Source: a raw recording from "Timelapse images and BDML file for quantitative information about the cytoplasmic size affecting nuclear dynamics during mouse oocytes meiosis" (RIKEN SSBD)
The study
The authors filmed live mouse oocytes with normal, experimentally halved or doubled cytoplasm through meiosis I by 3D confocal time-lapse, to test whether cytoplasm size affects the acentrosomal spindle and chromosome alignment.

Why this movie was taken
It is one of several recordings made to track kinetochores and follow chromosome positions. Whether this oocyte's cytoplasm was normal, halved or doubled is not recorded. Magenta: chromosomes (H2B-mCherry). Green: kinetochores (2mNeonGreen-CENP-C). The spindle is unlabelled and may be seen side-on, tilted or end-on. Single panel, 53 µm field around the chromosomes, smaller than the cell; 0.133 µm per pixel. 31 frames, 3 min apart as listed by the archive (0 to 90 min from the first frame shown), perhaps only part of meiosis I; time of nuclear envelope breakdown is not recorded. Each frame is a maximum projection of 29 planes 1 µm apart, so depth is lost and chromosomes at different depths can overlap. Contrast is fixed. The series was reversed because companion series are numbered backwards in time; its direction is inferred and unconfirmed. Whole-field shifts may be microscope re-centring.

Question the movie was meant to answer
How are the chromosomes and their kinetochores positioned relative to one another, and how, if at all, do these positions change over time?

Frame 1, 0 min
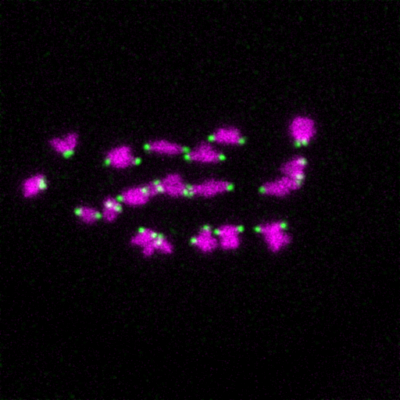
The system is a mouse oocyte in meiosis I, whose 20 bivalents (paired homologous chromosomes) must align before the homologs separate. CENP-C marks the kinetochores, where spindle microtubules attach, and H2B marks chromatin. In other work on mouse oocytes, the two sister kinetochores of each homolog act largely as one unit, so a correctly attached bivalent has its two kinetochore units pulled toward opposite poles while chiasmata hold the homologs together. The spindle forms without centrosomes, and the study asks whether cytoplasm size affects how well it aligns the bivalents.

Here the bivalents are unaligned, consistent with prometaphase. Roughly twenty chromatin bodies, some overlapping in projection, spread about 39 µm along one axis and 19 µm across it, with no single plate. Many central bivalents lie along the long axis with kinetochores at both ends, some about 5 µm apart, suggesting bipolar stretch on a spindle probably seen near side-on. In the lower row, kinetochores face inward and arms outward, as expected for bivalents riding the surface of the unlabelled spindle. Three outlying bivalents, two at one end and one at the other, hold their kinetochores close together and facing inward, so they are probably not yet stretched between the poles, although a tilted bivalent could look similar.

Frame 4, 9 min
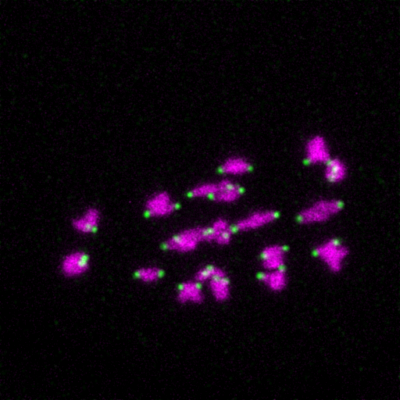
The spindle is still sorting bivalents individually, and no plate forms: chromatin still spans about 38 µm. The outlier with paired kinetochores beside the four-bivalent end group gains tension or a new orientation. Its CENP-C spots separate from about 1 to 3 µm by 3 min and stay apart, roughly parallel to the long axis, suggesting attachment toward both poles, though turning in depth could add to this. The two outliers at the opposite end keep their kinetochores close together and remain peripheral.

One bivalent with close kinetochores appears to leave the small stretched bivalent near that end and join the lower row. It moves about 7 µm farther from the outermost chromosome, mostly by 6 min, while the central row holds position. It is probably sliding along the spindle surface by lateral microtubule contacts, before full stretch. At the other end, a bivalent shifts outward by about 2 µm, so movement is not uniformly inward.

The array also tilts by 10–15°, consistent with whole-spindle rotation.

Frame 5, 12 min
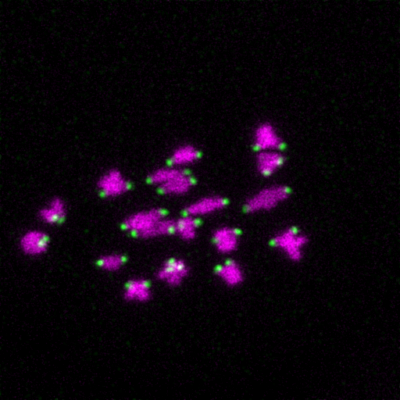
The spindle is still adjusting bivalents one by one, and alignment remains incomplete. At the four-bivalent end, the bivalent with close kinetochores moves inward about 2.5 µm relative to the array, and its CENP-C spots separate from about 1.3 to 2.3 µm. Its upper neighbour's also widen, from about 2.9 to 3.6 µm. Both changes fit growing pull toward opposite poles, although turning in depth could contribute.

Attachment does not progress uniformly. In the lower row, one bivalent drops away from its neighbour while its kinetochore spacing shrinks from about 3 to 1.6 µm, so it has either turned or lost tension, perhaps through an attachment being released for correction. Two other lower-row bivalents now overlap in projection.

In the central row, overlapping bivalents resolve into two that appear stretched over 5–6 µm and one compact body. The two opposite outliers keep paired kinetochores, and chromatin still spans about 38 µm. The array's shared shift of about 6 µm could be re-centring, so it is not evidence of congression.

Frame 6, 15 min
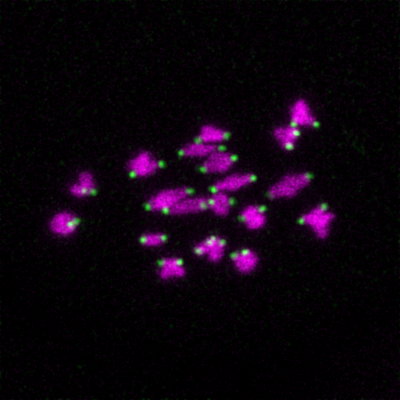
The spindle is repositioning individual bivalents along its length, without yet gathering a plate. After discounting the shared shift of about 5 µm, probably re-centring, several bivalents near the ends move inward: the small stretched one by about 1.5 µm, and at the four-bivalent end the long stretched one by about 1.4 µm and the inner of the upper pair by a similar amount. In the upper row, a bivalent slides about 1.5 µm away from the middle, so movement is not all congression. Its CENP-C spots travel together at a near-constant 4.5 µm, as expected if fibres on one side shorten while those opposite lengthen.

The upper pair's kinetochore spacings shrink, from about 3.6 to 3.0 and 2.3 to 2.0 µm, weakening my earlier reading of steadily growing pull; fluctuating tension or turning fits better. The displaced lower-row bivalent does not return to the neighbour it left. It moves more than 2 µm along the row toward the outlier side, its kinetochores still about 1.5 µm apart. Both opposite outliers remain peripheral, and the 38 µm span is unchanged.

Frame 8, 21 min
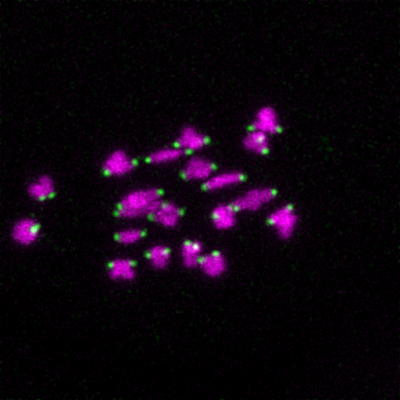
The spindle is still moving bivalents independently along its length, in both directions, so this remains prometaphase without a plate. Relative to the array's mean (whose shared shift of about 4 µm may be re-centring), a stretched central bivalent slides about 3 µm toward the four-bivalent end. Its kinetochores stay 4.6–5.5 µm apart, supporting coordinated fibre shortening and lengthening under sustained bipolar pull. Its compact neighbour moves about 3 µm the other way, mostly after 18 min, so the two separate from about 3 to 8.6 µm. That neighbour's own CENP-C spots open along the axis from about 2.7 to 4.2 µm, so it too probably comes under pull from both poles as it slides.

In the lower row, one bivalent moves past the small stretched one toward the outliers, largely by 18 min, and the overlapping pair separates.

The previously displaced lower-row bivalent's CENP-C spacing goes from about 1.6 to 3.4 and back to 2.3 µm, while the outermost upper bivalent's recovers to about 3.8 µm. Both support fluctuating tension or turning rather than steady gain. The opposite outliers keep their kinetochores close together, and the 38 µm span persists.

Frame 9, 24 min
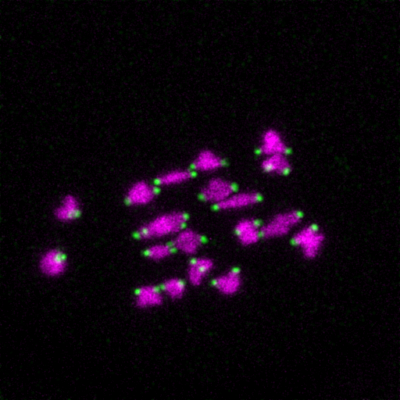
The spindle is still moving bivalents one at a time, and no plate forms. After discounting a shared shift of about 4 µm that could be re-centring, the outermost upper bivalent moves about 1.5 µm inward with its kinetochores still about 4 µm apart. At the opposite side, the small stretched one moves about 1.6 µm toward the middle. A thin upper bivalent slides outward by about 1.5 µm, so movement still runs both ways.

Kinetochore geometry changes alongside. The inner upper bivalent's CENP-C spots swing from across the long axis to nearly along it, separating from about 1.7 to 2.3 µm. This fits turning toward bipolar attachment and shows that orientation contributes to its spacing changes. The lower-row bivalent nearest the four-bivalent end widens from about 2.2 to 3.2 µm, perhaps gaining tension, though turning in depth is possible.

In the central mass, four CENP-C spots mark two overlapping stretched bivalents, bringing the count to the expected twenty. Both outliers keep close kinetochores, and the 38 µm span persists.

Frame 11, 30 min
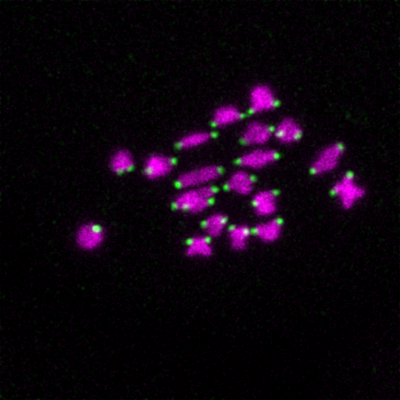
The spindle starts to gather more of the bivalents inward, but congression stays selective and no plate forms. After discounting a shared shift of about 7 µm that could be re-centring, the outermost upper bivalent slides about 4.5 µm toward the middle. Its CENP-C spots stay about 4 µm apart, as expected for a bivalent moved while pulled from both sides. Its inner neighbour follows by about 3 µm, and the lower-row bivalent nearest the outliers moves in by about 2 µm. The small stretched bivalent, which has been sliding in from the outlier end since the start with its kinetochores about 3–3.5 µm apart, now overlaps a long central one. It is the steadiest congression so far, made under apparent bipolar pull.

The other two members of the four-bivalent end group stay behind, and the long stretched one moves about 2.5 µm farther out, turning off the main axis.

The upper outlier leaves its partner and moves about 3 µm inward, its kinetochores opening from about 0.7 to 1.9, then 1.4 µm. This probably marks early capture or turning rather than stable bipolar tension. The lower outlier's kinetochores merge in projection and it remains peripheral, helping keep the overall span near 38 µm.

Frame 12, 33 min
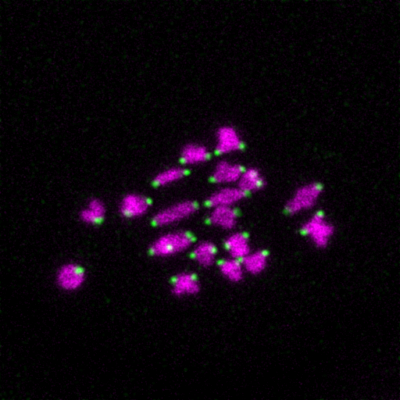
The spindle continues to slide bivalents independently, and the plate still does not form. After discounting a shared shift of about 6 µm, possibly re-centring, the lower row moves about 1.5–2 µm toward the four-bivalent end's side, while several upper bivalents move 1–2 µm the opposite way. A spindle tilt of roughly 5° explains only part of this. The lower-row bivalents nearest the outliers thereby approach the middle, but others move past it, so this is not simple congression.

The compact upper bivalent, probably the former inner one, moves inward about 2 µm, yet its CENP-C spots swing back across the spindle axis and close from about 2.4 to 1.4 µm. That weakens my 24 min reading that it was gaining bipolar attachment. The upper outlier likewise fails to progress: its kinetochores merge in projection and it shifts back about 1.5 µm toward its partner, as expected if early contacts were unstable, or if it turned in depth. The long central bivalents remain stretched over 5–6 µm, and the span narrows only slightly, to about 37 µm.

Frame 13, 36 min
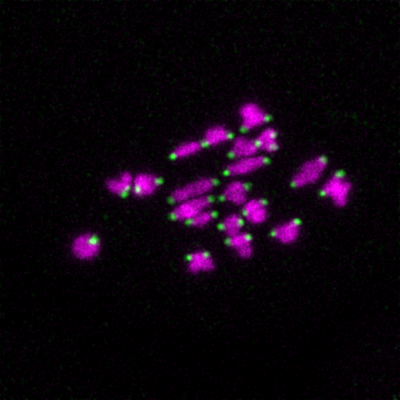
The spindle still moves bivalents independently and in both directions, so this remains prometaphase without a plate. After discounting a shared shift of about 4 µm that could be re-centring, the end lower-row bivalent slides about 2 µm away from its neighbours toward the four-bivalent end, keeping its kinetochores about 3.5 µm apart. The long stretched bivalent at that end moves inward by about 1.7 µm, still stretched over 5 µm.

At the opposite end, the bright bivalent that is the upper outlier's nearest neighbour drifts outward while the upper outlier moves inward, closing their gap from about 5.5 to 3.5 µm. The bright one's kinetochores are now about 3 µm apart, down from 4 µm at 24 min, so it may be losing tension or turning in depth. The outlier's CENP-C spots stay close together, so it probably travels by lateral or one-sided contacts. The compact upper bivalent's spots open only slightly and still lie across the axis, facing the same end, so bipolar attachment remains doubtful.

The small stretched bivalent partly separates from the long central one it had overlapped, their kinetochores about 3.5 and 5.6 µm apart, so it has kept its stretch while moving into the array. The lower outlier is still peripheral, and the span remains 37–38 µm.

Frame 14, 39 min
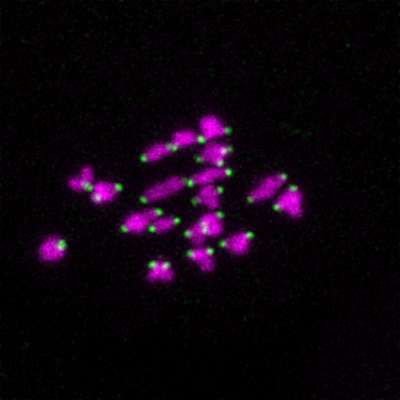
The spindle draws its four-bivalent end group inward, so chromatin span shortens from about 37 to 35 µm, the clearest narrowing so far, but still without a plate. After discounting a shared shift of about 5 µm, possibly re-centring, the outermost bivalent and the end lower-row one each move in by roughly 1–1.5 µm. The latter partly reverses its 36 min slide and holds its kinetochores near 3.7 µm, as expected for back-and-forth movement under bipolar pull. A rotation of a few degrees accompanies this, and tilt in depth could add to the shortening.

The compact upper bivalent also moves inward about 2 µm, now overlapping its neighbour. Its CENP-C spots stay about 1.7 µm apart and across the axis, so it travels without evident bipolar stretch.

In the central mass, one stretched bivalent slides about 1.7 µm toward the outliers while the long one above moves oppositely; both stay stretched over 5–6 µm. The lower outlier remains peripheral, its kinetochores close together.

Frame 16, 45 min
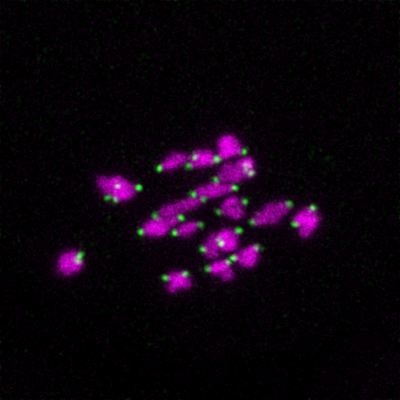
The spindle holds the 35 µm chromatin span reached at 39 min, so that narrowing lasts, but bivalents still slide independently and no plate forms. After discounting a shared shift of about 3 µm that could be re-centring, the long bivalent at the four-bivalent end moves about 2 µm, inward and across the axis, mostly by 42 min. It leaves the outermost bivalent behind and stays stretched over 5.5 µm. A thin central bivalent slides about 2 µm toward the outliers while its compact neighbour moves the other way, both under apparent bipolar pull.

In the lower row, the bivalent nearest the outliers steadily widens its CENP-C spacing, from about 1.8 to 2.8 µm, suggesting growing tension or turning in depth.

The compact upper bivalent shifts about 1–2 µm back outward, as expected if its attachment remains unstable. The upper outlier now overlaps its bright neighbour, leaving their kinetochore pairing ambiguous. The lower outlier remains peripheral, its close kinetochores facing inward.

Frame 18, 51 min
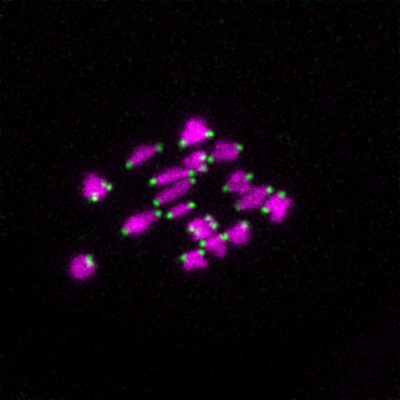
The spindle draws several bivalents inward, and the chromatin span shortens from about 35 to 31 µm, mostly by 48 min, though no plate forms. The array also rotates roughly 10°. Several CENP-C spacings shrink by about 5–15%, so tilt in depth may explain part of the shortening.

Tilt cannot easily explain the relative sliding. The two long central bivalents move from end-to-end to side by side, still stretched over 5–6 µm, and the overlapping lower central pair also comes into register. After discounting a shared shift of about 3 µm, possibly re-centring, the lower-row bivalent nearest the outliers, the outermost bivalent and the lower outlier each move inward by 2–3 µm. A compact central bivalent goes outward by about 3 µm. In the upper row, the stretched bivalent beside the uppermost one slides into overlap with it, leaving two CENP-C spots close together on each side.

The compact upper bivalent moves inward about 3–4 µm with close kinetochores trailing, so it probably congresses without stable bipolar attachment, perhaps by lateral transport or microtubules pushing its arms. The upper outlier still overlaps its bright neighbour peripherally.

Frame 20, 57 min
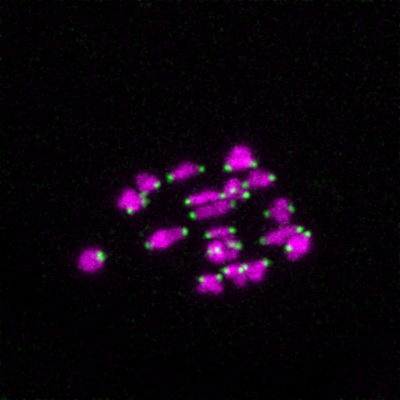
The spindle mainly rotates as a unit, about 12° in the imaging plane, and the bivalents largely keep their relative arrangement. Stretched bivalents throughout the array turn together, while the span stays near 31 µm. The 51 min narrowing therefore persists, but no plate forms.

Beyond this rotation and a shared shift of about 5 µm, possibly re-centring, the small stretched bivalent, now central, slides a further 1.5 µm toward the four-bivalent end, its kinetochores still about 3.3 µm apart. The long central pair overlaps, then separates again, each still stretched over 5–6 µm. At the far end, the outermost bivalent moves away from the long one and back, as expected for oscillation.

The compact upper bivalent's CENP-C spots widen from about 1.4 to 1.9 µm and turn closer to the spindle axis, perhaps renewing bipolar attachment, though a similar swing reversed at 33 min.

The upper outlier and its bright neighbour separate in projection by 54 min, the dimmer outlier now slightly farther in. The outlier's spots, under 1 µm apart before the overlap, are about 2.2 µm apart, suggesting partial reorientation. The bright bivalent's have instead closed from about 3 to 2.3 µm, by lost tension or turning in depth. The lower outlier stays peripheral with close, inward-facing kinetochores.

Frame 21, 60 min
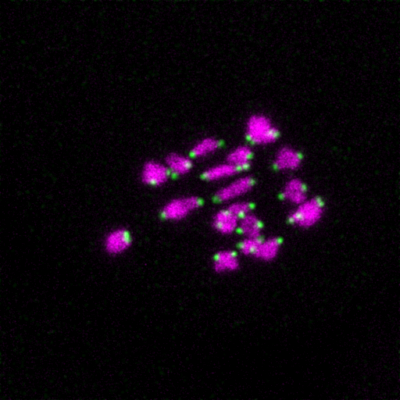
The spindle draws its peripheral bivalents inward, and the chromatin span shortens from about 31 to 29 µm, still without a plate. After discounting a shared shift of about 4 µm that could be re-centring, and a rotation of roughly 5°, the upper outlier moves inward by about 1.5–2 µm, ahead of its bright neighbour, and the lower outlier by about 1 µm. The upper outlier keeps its spots about 2.3 µm apart, so its partial reorientation persists; the bright one's stay at a similar spacing and do not regain the stretch lost earlier. The lower outlier's stay close, suggesting transport without bipolar stretch.

At the four-bivalent end, the outermost bivalent moves inward and now overlaps the long one, while a short upper bivalent slides outward by about 1.5 µm.

The compact upper bivalent's spots swing back across the axis and close to about 1.5 µm, so its apparent 57 min gain did not last.

The bright uppermost body still shows two CENP-C spots on each side, as since 51 min, as expected for two overlapping bivalents, although partly resolved sister kinetochores are possible.

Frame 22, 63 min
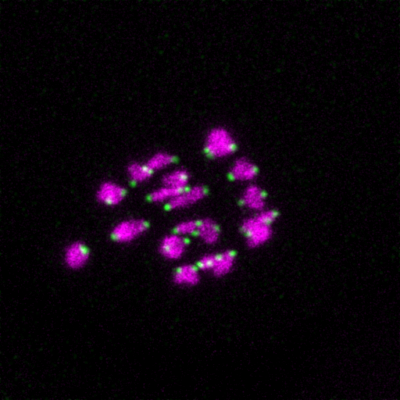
The spindle keeps redistributing bivalents in both directions, without net congression: chromatin span stays near 29 µm and no plate forms. After discounting a shared shift of about 6 µm, possibly re-centring, the compact upper bivalent slides about 2.5 µm away from the four-bivalent end and reaches the middle. Its CENP-C spots stay about 1.6 µm apart, across the axis and trailing. Chromatin leads, as at 51 min, which favours microtubules pushing its arms over a stable pull from both poles.

Neighbouring bivalents shift more modestly. The upper long central bivalent slides about 1.5 µm toward the outliers and now overlaps the lower, which stays stretched over about 5.5 µm. Below them, a bright bivalent and the small stretched one separate in projection, each with spots roughly 3 µm apart along the axis, as expected under bipolar pull.

The upper outlier moves about 1.4 µm inward and overlaps its stretched neighbour in the upper row, so it has joined the main group, though overlap obscures the kinetochore pairing. The bright bivalent it leaves behind keeps spots about 2.2 µm apart at the edge. The lower outlier's remain close, so its bipolar stretch still appears lacking.

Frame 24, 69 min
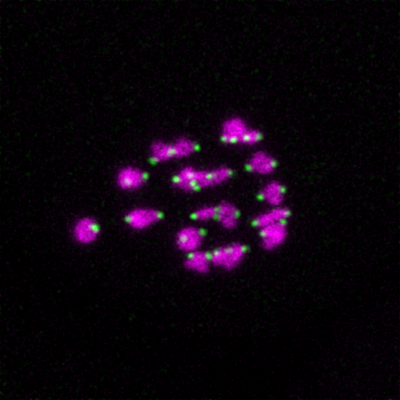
The spindle mainly turns as a unit by roughly 7–10°, carrying the bivalents with it, so congression makes no net progress. The chromatin span stays near 29 µm and no plate forms. After discounting this turn and a shared shift of about 3 µm that could be re-centring, most bivalents move less than 1 µm. The lower outlier follows the rotation closely, so it is probably coupled to the spindle, although its CENP-C spots remain close together and inward-facing.

The exceptions are central. The lower long bivalent slides about 1.5 µm, partly toward the four-bivalent end, still stretched over about 5 µm. The compact upper bivalent moves about 1.5 µm, mostly across the axis, into overlap with the long pair, leaving kinetochore pairing ambiguous.

The uppermost body resolves into a bright and a thin bivalent with four CENP-C spots in a row, favouring overlap over the resolved sister kinetochores considered at 60 min. At the four-bivalent end, two overlapping bivalents also separate in projection, with spots about 4.6 and 3.2 µm apart, consistent with bipolar pull.

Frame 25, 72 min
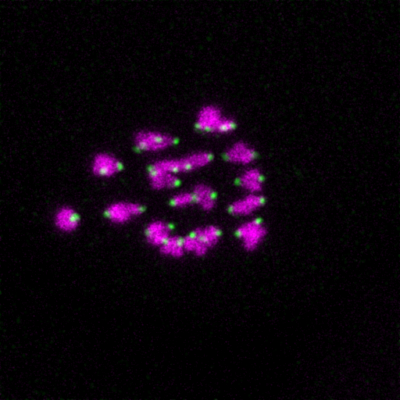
The spindle keeps sliding bivalents individually, and chromatin still spans about 28–29 µm without a plate. A shared shift of about 3 µm could be re-centring.

The main change is in the overlapping central trio. The compact upper bivalent now appears as a short body beside the long pair, with CENP-C spots about 3.6 µm apart and roughly along the spindle axis. At 69 min its likely spots were under 1 µm apart. This fits turning into bipolar attachment, the strongest sign so far, but overlap leaves the pairing uncertain and earlier gains reversed. The long bivalents remain stretched over about 5 µm.

Relative to the array, the brighter bivalent of the lower row slides about 1.5 µm toward the outliers, its kinetochores widening from about 2.7 to 3.2 µm. At the four-bivalent end, the bright bivalent moves about 1.3 µm across the axis, away from its thin neighbour. In the upper row, the former upper outlier and its stretched neighbour slide into greater overlap. The bright peripheral bivalent that the former outlier left behind keeps spots about 2.3 µm apart; the lower outlier still lacks evident bipolar stretch.

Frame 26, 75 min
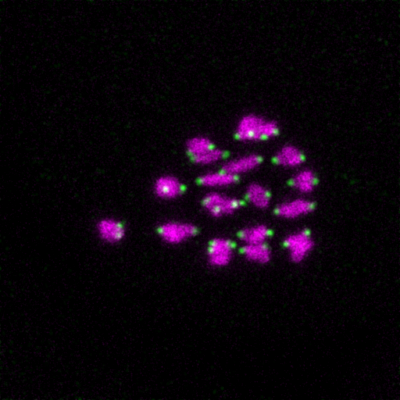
The spindle moves several bivalents on the outlier side inward, yet chromatin still spans about 29 µm because the lower outlier lags behind. A shared shift of nearly 7 µm could be re-centring. Relative to the array, the bright peripheral bivalent moves about 2–2.5 µm inward and across the axis, its kinetochores still about 2.3 µm apart. In the upper row, the former upper outlier and its overlapping neighbour show two CENP-C spots toward each end, about 3 µm or more apart however they are paired, so the former outlier has probably become bipolar. The lower outlier's spots resolve to just over 1 µm apart but both face inward, so it still shows no sign of bipolar stretch.

In the lower row, the brighter bivalent reverses its 72 min slide and overlaps its neighbour, as expected for oscillation. Another probably slides about 1.5–2 µm into register beneath its neighbour; both carry kinetochores 3–4 µm apart along the axis, consistent with bipolar pull.

The compact upper bivalent leaves the long pair, probably moving about 2 µm across the axis to overlap the thin central one. All four CENP-C spots there lie roughly along the axis, so its new orientation appears to persist, although pairing is ambiguous. The long pair separates lengthwise in projection, still stretched over about 5 µm. No plate forms.

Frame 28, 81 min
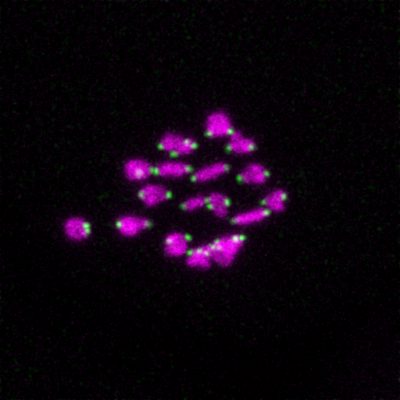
The spindle keeps sliding bivalents independently, in both directions, so chromatin still spans 29–30 µm without a plate. A shared shift of about 5 µm, mostly after 78 min, could be re-centring.

Relative to the array, the compact upper bivalent probably leaves the thin central one and moves almost 4 µm toward the outliers. Its CENP-C spots stay almost 4 µm apart, parallel to the axis, and now pair clearly. This supports the 72 min reading of bipolar attachment, so the slide probably reflects coordinated fibre shortening and lengthening, away from the middle.

In the lower row, the bivalent at the four-bivalent end moves inward about 4 µm in two similar steps, overlapping its neighbours. The two that overlapped at 75 min separate, one shifting toward that end.

The bright peripheral bivalent's spots close from about 2.3 to 1.8 µm, by lost tension or turning. The lower outlier's remain under 1 µm apart and inward-facing, still without evident bipolar stretch.

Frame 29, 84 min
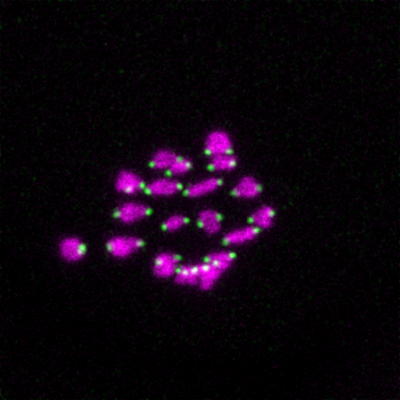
The spindle keeps sliding individual bivalents in both directions, with no plate. A shared shift of about 2.7 µm could be re-centring. Relative to the array, the former compact upper bivalent, if I have followed it correctly, continues about 1.6 µm toward the outliers. Its CENP-C spacing widens along the axis from about 3.6 to 4.3 µm. This further supports bipolar attachment, and shows that such a bivalent can still move away from the middle. A thin central bivalent follows by about 1.2 µm, clearing its rounder neighbour.

The uppermost bivalent and the one beside it slide about 1.2 µm in opposite directions and come into register. In the lower row, one overlapping bivalent slides about 1.5 µm toward the outliers, lining up the row's kinetochores along its inward face, as expected for bivalents on the spindle surface.

Chromatin span dips to about 28.5 µm, within recent fluctuation. The bright peripheral bivalent's spots stay about 1.9 µm apart; the lower outlier's remain close and inward-facing, still without evident bipolar stretch.

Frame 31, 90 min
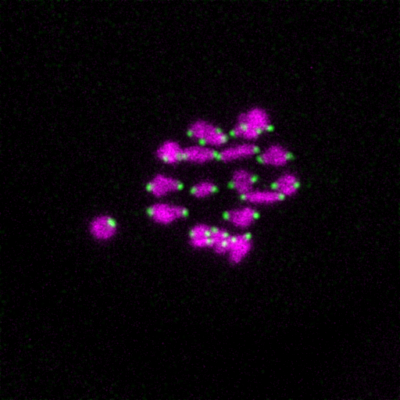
The spindle gathers most of its bivalents inward but leaves the lower outlier behind, so congression is still incomplete when the recording ends. Without that outlier, chromatin length falls from about 22 to 20 µm; with it, the span stays near 28 µm. After discounting a shared shift of about 6 µm, possibly re-centring, bivalents near both ends move inward by 1–1.5 µm. The outlier's gap to its neighbour widens from about 7 to 8.5 µm, mostly after 87 min. Its CENP-C spots remain under 1 µm apart and inward-facing, so bipolar stretch never becomes evident.

One lower-row bivalent moves about 2 µm inward and clear of the row, its kinetochores widening from about 3.4 to 4 µm. A thin neighbour lengthens from about 4.3 to 5.1 µm and turns into line with others, suggesting more tension or less tilt in depth.

If the inferred time direction is right, the span shortened from about 39 to 28 µm over 90 min, yet no plate formed: many bivalents appear bipolar and stretched while still spread along the spindle.

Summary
In a mouse oocyte in meiosis I, spindle microtubules pull each bivalent's two kinetochore units toward opposite poles while chiasmata hold the homologs together. Balanced pulling should gather the bivalents into a plate. Here they stayed in apparent prometaphase throughout.

At 0 min, about 20 bivalents spread over 39 µm. Many already appeared bipolar, with CENP-C spots up to 5–6 µm apart. They slid individually in both directions, and chromatin span stayed near 38 µm until about 30 min. It then shortened to 35 µm by 39 min, 31 µm by 51 min and 29 µm by 60 min, with little net change afterward. The array also turned as a unit, notably at 51–57 and 69 min.

Bivalents gathered by different routes. A small stretched one slid about 11 µm from the outlier end to near the middle by 57 min, its kinetochores about 3–3.5 µm apart throughout. The upper outlier started with close kinetochores, joined the upper row by 63 min and probably became bipolar by 75 min. Its bright neighbour stayed at the edge while its kinetochore spacing fell from about 4 to 2 µm. One compact upper bivalent apparently alternated between orientations, crossed the middle, and seemed bipolar from 72 min. The lower outlier stayed behind. At 90 min the others spanned about 20 µm, without a plate.

All of this assumes the inferred time direction is right. Two companion recordings, reversed the same way, support it: their spread bivalents also gather, and one then enters anaphase.

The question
The movie answers partly. Most bivalents hold their kinetochores apart, roughly parallel to a shared axis. Peripheral ones often carry kinetochores on the inward face and arms outward, which suggests they sit on the spindle surface (0, 24 and 90 min). Their positions change by independent, reversible sliding and by gradual inward gathering (0, 45 and 90 min). The lower outlier keeps close, inward-facing kinetochores throughout.

Lost depth makes spacings minimum values and leaves overlapping pairs ambiguous. Time direction is not proven by this movie itself, possible re-centring hides absolute movement, and the record may be incomplete. Without cytoplasm size, it cannot show what cytoplasm size does to alignment.

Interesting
1. Stretch and alignment seem uncoupled. The longer bivalents are stretched over about 5 µm while the array is widest, and their median spacing eases to about 4.3 µm as it shortens, instead of rising. Short bivalents change little (about 3.1 to 2.9 µm), which argues against tilt alone. Bipolar tension may precede centring. In other work, inner chromosomes stretch earlier than outer ones (PMC12457643). Moderately sure; test with 3D kinetochore tracks and labelled microtubules.

2. The lower outlier moves with the array yet never visibly stretches. It may be attached to one pole, or held laterally beyond it. The persistence is clear, the cause uncertain. In two companion recordings a similar lone bivalent rejoined the group, so this one may only be late; but in other work rare misaligned bivalents do not hold back the first division (PMC3898714). Test with cold-stable fibre imaging, MAD2 staining, and longer filming to see whether it aligns or missegregates.

3. The compact upper bivalent apparently moved inward, chromatin leading, with close kinetochores (51 and 63 min) before stretching (72–90 min), and ended about 9 µm beyond the middle. Forces on its arms may bring it inward before bipolar attachment. Low confidence, because overlap obscures its identity, although its chromatin amount matches before and after. Test by photo-marking single bivalents and inhibiting chromokinesins such as KIF22.

